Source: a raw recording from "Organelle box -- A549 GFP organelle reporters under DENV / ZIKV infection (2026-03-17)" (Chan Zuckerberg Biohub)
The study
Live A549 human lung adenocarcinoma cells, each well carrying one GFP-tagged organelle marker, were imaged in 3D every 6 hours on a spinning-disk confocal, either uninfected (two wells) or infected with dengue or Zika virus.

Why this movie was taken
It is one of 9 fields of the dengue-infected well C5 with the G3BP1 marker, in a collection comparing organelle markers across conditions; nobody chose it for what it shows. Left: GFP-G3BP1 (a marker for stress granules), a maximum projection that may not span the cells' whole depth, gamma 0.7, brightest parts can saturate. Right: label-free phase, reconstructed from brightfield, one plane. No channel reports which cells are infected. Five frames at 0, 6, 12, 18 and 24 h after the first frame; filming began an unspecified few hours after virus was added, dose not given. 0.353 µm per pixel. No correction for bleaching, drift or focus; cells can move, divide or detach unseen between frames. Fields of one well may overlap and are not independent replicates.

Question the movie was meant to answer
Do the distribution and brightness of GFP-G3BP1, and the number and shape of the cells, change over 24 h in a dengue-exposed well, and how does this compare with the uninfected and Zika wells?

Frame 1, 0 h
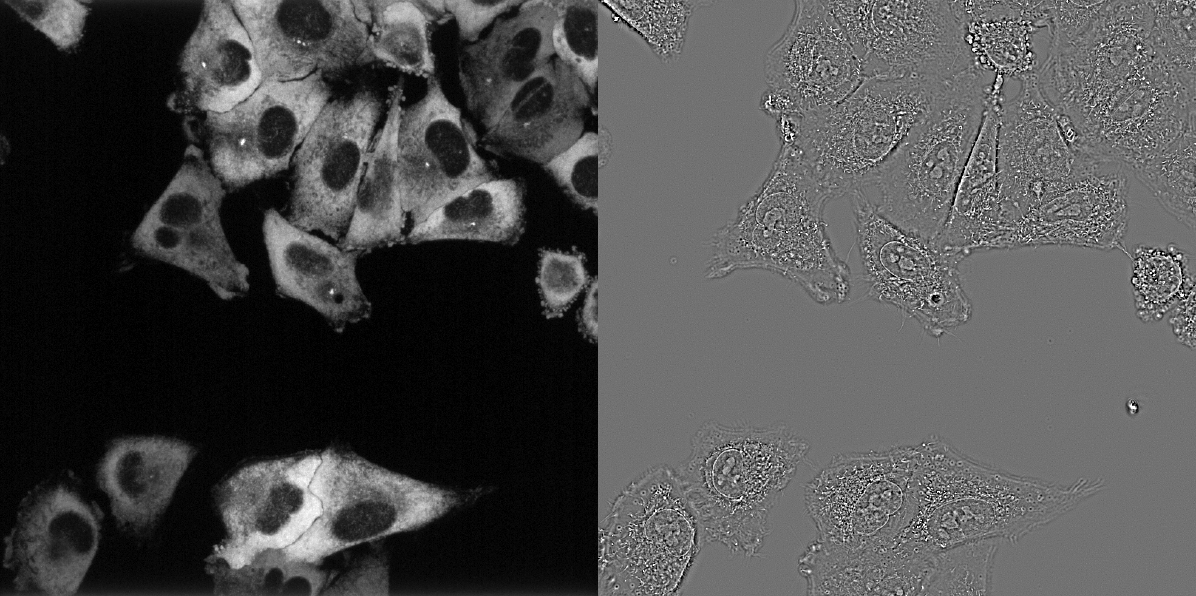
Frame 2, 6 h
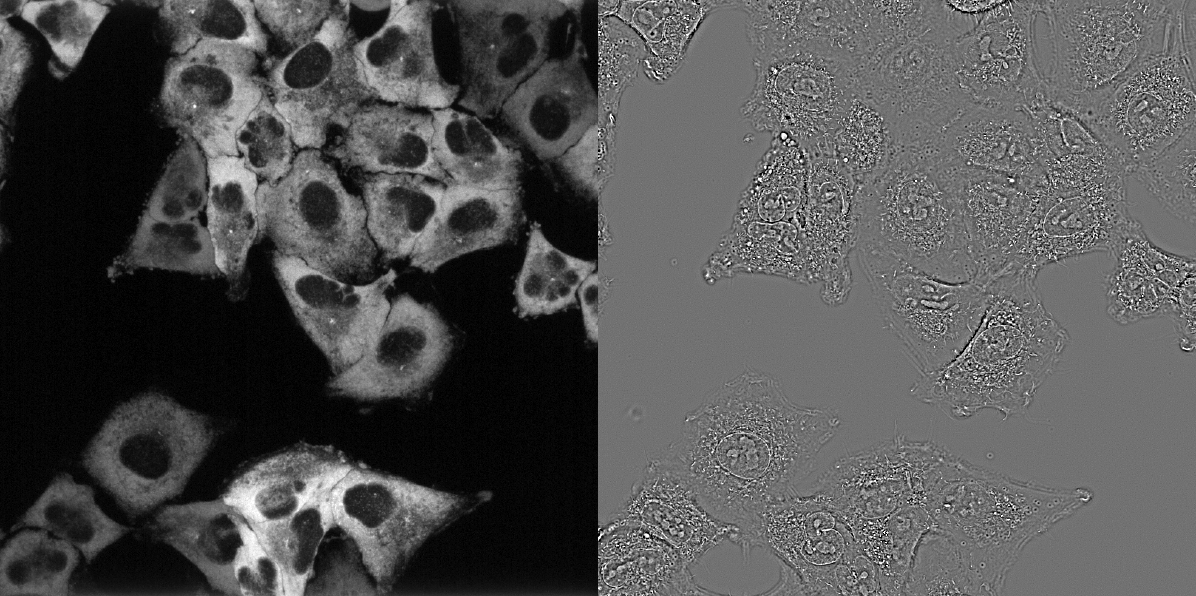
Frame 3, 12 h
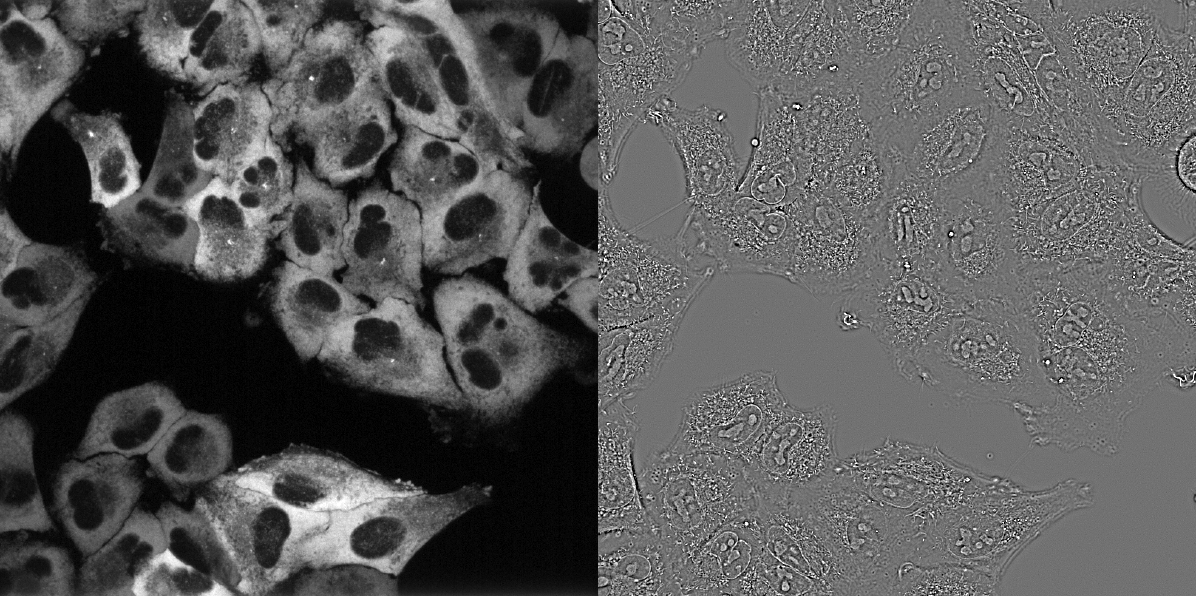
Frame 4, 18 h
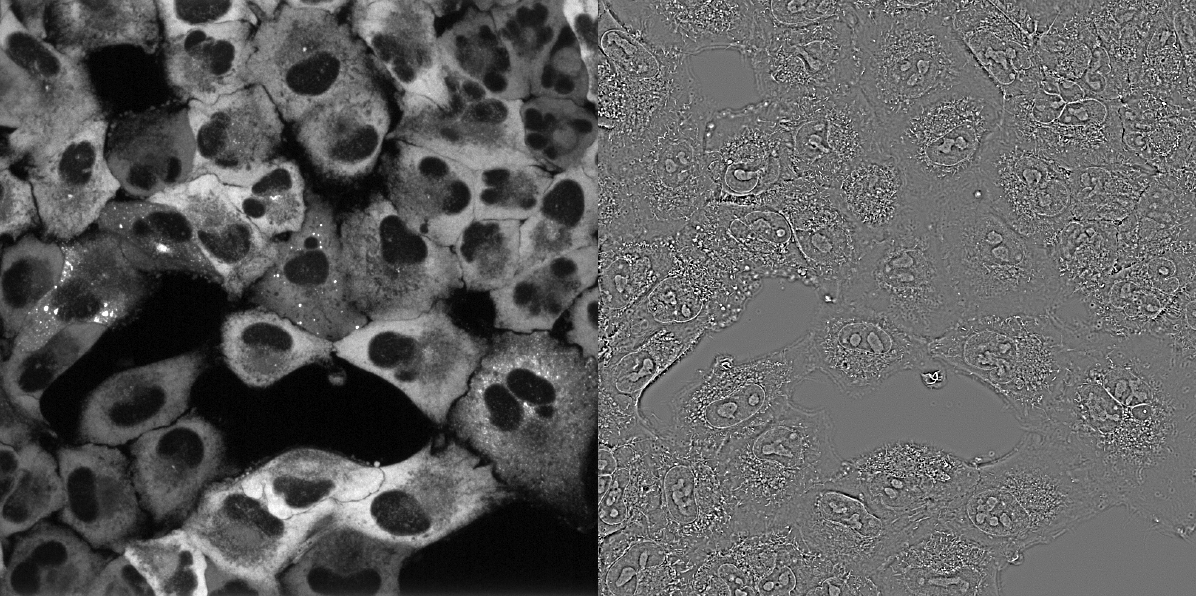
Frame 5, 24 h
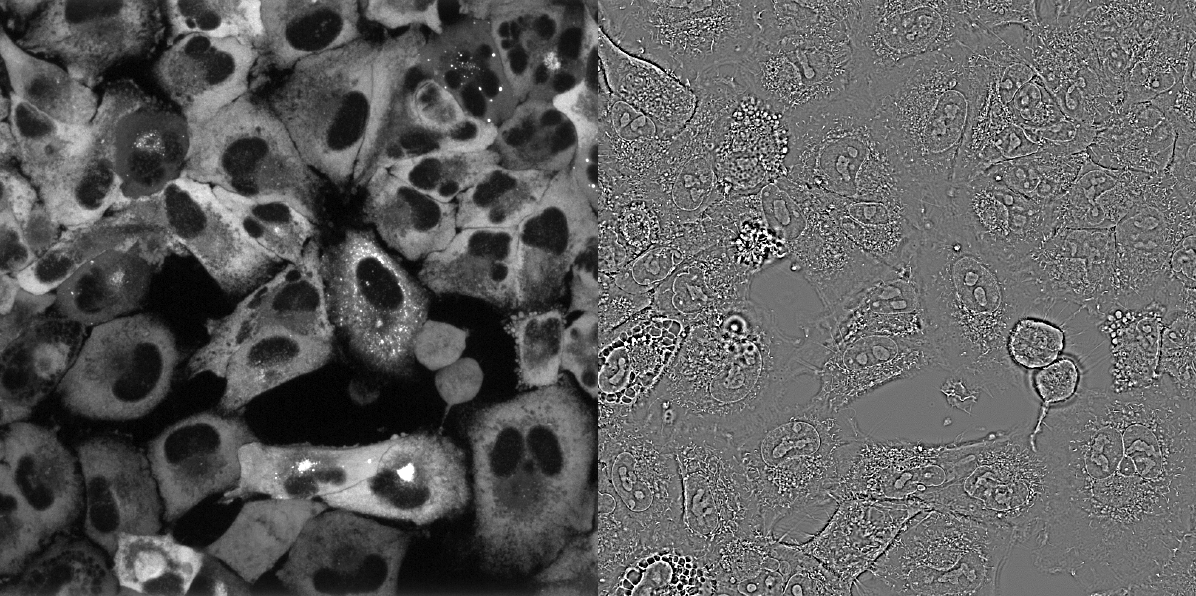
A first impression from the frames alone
Fine G3BP1 puncta appear and then almost vanish in one recognisable binucleate cell. Seen: a cell with two large nuclei and a micronucleus has diffuse G3BP1 at 12 h. At 18 h it holds many fine puncta, brightest around and between the nuclei, and at 24 h it is nearly uniform again and still well spread. Established: stress granules dissolve when translation resumes, and infection with some RNA viruses makes them oscillate; fixed aggregates should not clear. Inference: this cell condensed G3BP1 reversibly and survived. The unusual nuclei make its identity fairly secure despite the 6 h gaps. A micronucleus or polyploidy could be an alternative, non-viral source of stress.

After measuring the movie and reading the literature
One cell's brief G3BP1 speckling, cause unknown
One recognisable two-nucleus cell in a dengue-exposed well filled with fine specks of the stress-granule protein G3BP1 at 18 h and was almost smooth at 24 h, but similar specks were also seen in two cells of one uninfected field, so the film cannot say whether the virus caused them.

Stress granules form when a cell halts protein synthesis and dissolve when it resumes. The question was whether one dengue-exposed cell did this and survived. The deciding tests, z-stacks, a second granule marker, an infection stain and minute-scale filming, cannot be run here. The crude mass balance did not show the diffuse rise expected of dissolving puncta, though only about 6% of signal was in spots.

The observation holds for 1 of 1 target cell. Two large nuclei and a small one identify it in fluorescence and phase at 12, 18 and 24 h. Spots above 0.35 contrast number 2.5, 23.0 and 3.1 per 1000 µm², with the same course at three other thresholds. The cell remains spread and intact. Maximum projection, gamma and clipping are unlikely to create the 18 h puncta, but a projection not spanning the cell could hide puncta at 24 h. Its GFP nuclear edge is then 17% wider. A cell about 77 µm away shows crisp puncta in that frame, so focus was not lost across the field; local loss remains possible.

A gap-edge cell in the same well (DENV_6) falls from 32.4 to 5.7 between 12 and 18 h. Fine puncta are present in 4 of 5 other movies, by eye. One is uninfected: 2 cells in 1 of 2 uninfected fields. Their later smooth state is insecure: both are cut by the frame, and brightness or area changes between matched outlines. Thus puncta do not require virus, but an uninfected rise and fall is not established.

Evidence also runs the other way. At 18 and 24 h, all four virus fields hold more spots than both uninfected fields (24 h: 107.9-198.4 against 65.2-82.9 per 1e4 µm²), with one well per virus and mixed spot types. The main field itself was 103.4 at the start. By eye, virus wells are marked by round bright granules on smooth cytoplasm, which the target never showed. Its perinuclear G3BP1-poor area widened by 24 h, but its centre was as dark at 12 h, so it does not follow the puncta.

Best explanation: reversible G3BP1 condensation in a surviving cell, about 70%. Cause is untested: general stress about 45%, infection 40%, bystander 15%. That the specks are stress granules is inferred from the marker.

The record has no paper. The nearest paper opened, PMC5225315, states that few sporadically oscillating granules were found under dengue in Huh7 cells; its source, PMC3873964, could not be read. What is left as new is one cell in another line, of unknown infection state, and the caution that such specks need an uninfected baseline.

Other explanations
1. Virus-driven transient granules (about 40% given real condensation). For: fields at 24 h hold 107.9, 145.7, 114.7 (DENV) and 198.4 (ZIKV) spots per 1e4 µm² against 82.9 and 65.2 uninfected; at 18 h 96.3, 119.7, 153.2, 172.4 against 86.5 and 71.1. Fine puncta appear in all 4 virus fields, 1 of 2 uninfected. Against: this measure mixes several spot types; the main field was already 103.4 at 0 h; fine puncta occur in uninfected cells. By eye, the pattern that separates virus wells is round bright granules on smooth cytoplasm, which the target never showed.
2. Bystander response (about 15% given real condensation): known for feline calicivirus (PMC8976915, abstract only). Untested here.
3. Local focus or depth loss at 24 h (about 15%). For: nuclear edge 17% wider; no diffuse rise; projection may not span the cell. Against: crisp puncta elsewhere in the frame; phase not softer; nuclei sharp and puncta few at 12 h.
4. Different cell at 24 h (about 5%). Against: nuclear fingerprint in both channels.
5. Vesicular structures rather than condensates (about 10%): no second marker.
6. Polyploidy or micronucleus: not scored. Other fine-puncta cells looked mostly mononucleate, and a large multinucleate uninfected cell stayed smooth in the frames viewed; it remains possible for this cell.

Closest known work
Nearest opened: PMC5225315 (passages), which states that the group had earlier found dengue in Huh7 cells 'induced few sporadically oscillating SGs', while in its own analysis no SGs were detectable in dengue-infected Huh7. Same: rare, transient granules with dengue. Differs: Huh7, infection known; here A549, infection unknown. New here: only one more cell in another line, with an uninfected comparison.
PMC3873964 (Ruggieri 2012, its ref 56): oscillating translation and stress granules in virus infection by title; tried, not available.
PMC8857493 (opened passages): NS4B-NPL4-VCP stress-granule disassembly in flavivirus infection; G3BP puncta near replication membranes. Same: disassembly. Differs: Japanese encephalitis virus mechanism; no single-cell time course in the passages read.
PMC6613768 (opened passages): Zika and stress-granule proteins, mainly Huh7; abstract reports changed protein distribution and disrupted arsenite granules. No comparable time course in passages read.
PMC8976915 (not opened, abstract): granule-like structures in uninfected bystander cells, feline calicivirus.
PMC6399301 (not opened, abstract): granule formation varies with circadian time; non-viral variation.

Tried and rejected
Claim that uninfected cells show the same rise and fall: withdrawn as too strong. The bottom-edge cell goes 12.4, 50.7, 0 spots per 1000 µm² (6, 12, 18 h), but its median GFP jumps 32.3, 34.6, 59.4 and its outline is cut; the left-edge cell goes 0, 80.8, 0 (0, 6, 12 h) with median 71.8, 49.5, 44.4 and area 353, 195, 363 µm². Either could be a different cell or part of one; presence of puncta stands.
Whole-field spot density as a test of this puncta type: mixes centrosome-like dots, round granules and fine puncta. It favours virus wells and is reported in rivals.
First spot detector caught strips between nuclei; replaced by an isotropic-ring detector, which finds the visible punctate cells.
Mass balance: unfair, and no rise.
Following DENV_7 and ZIKV_7 fine-puncta cells: next-frame identity ambiguous. The punctate mononucleate cell of the main movie appears only in the last frame.

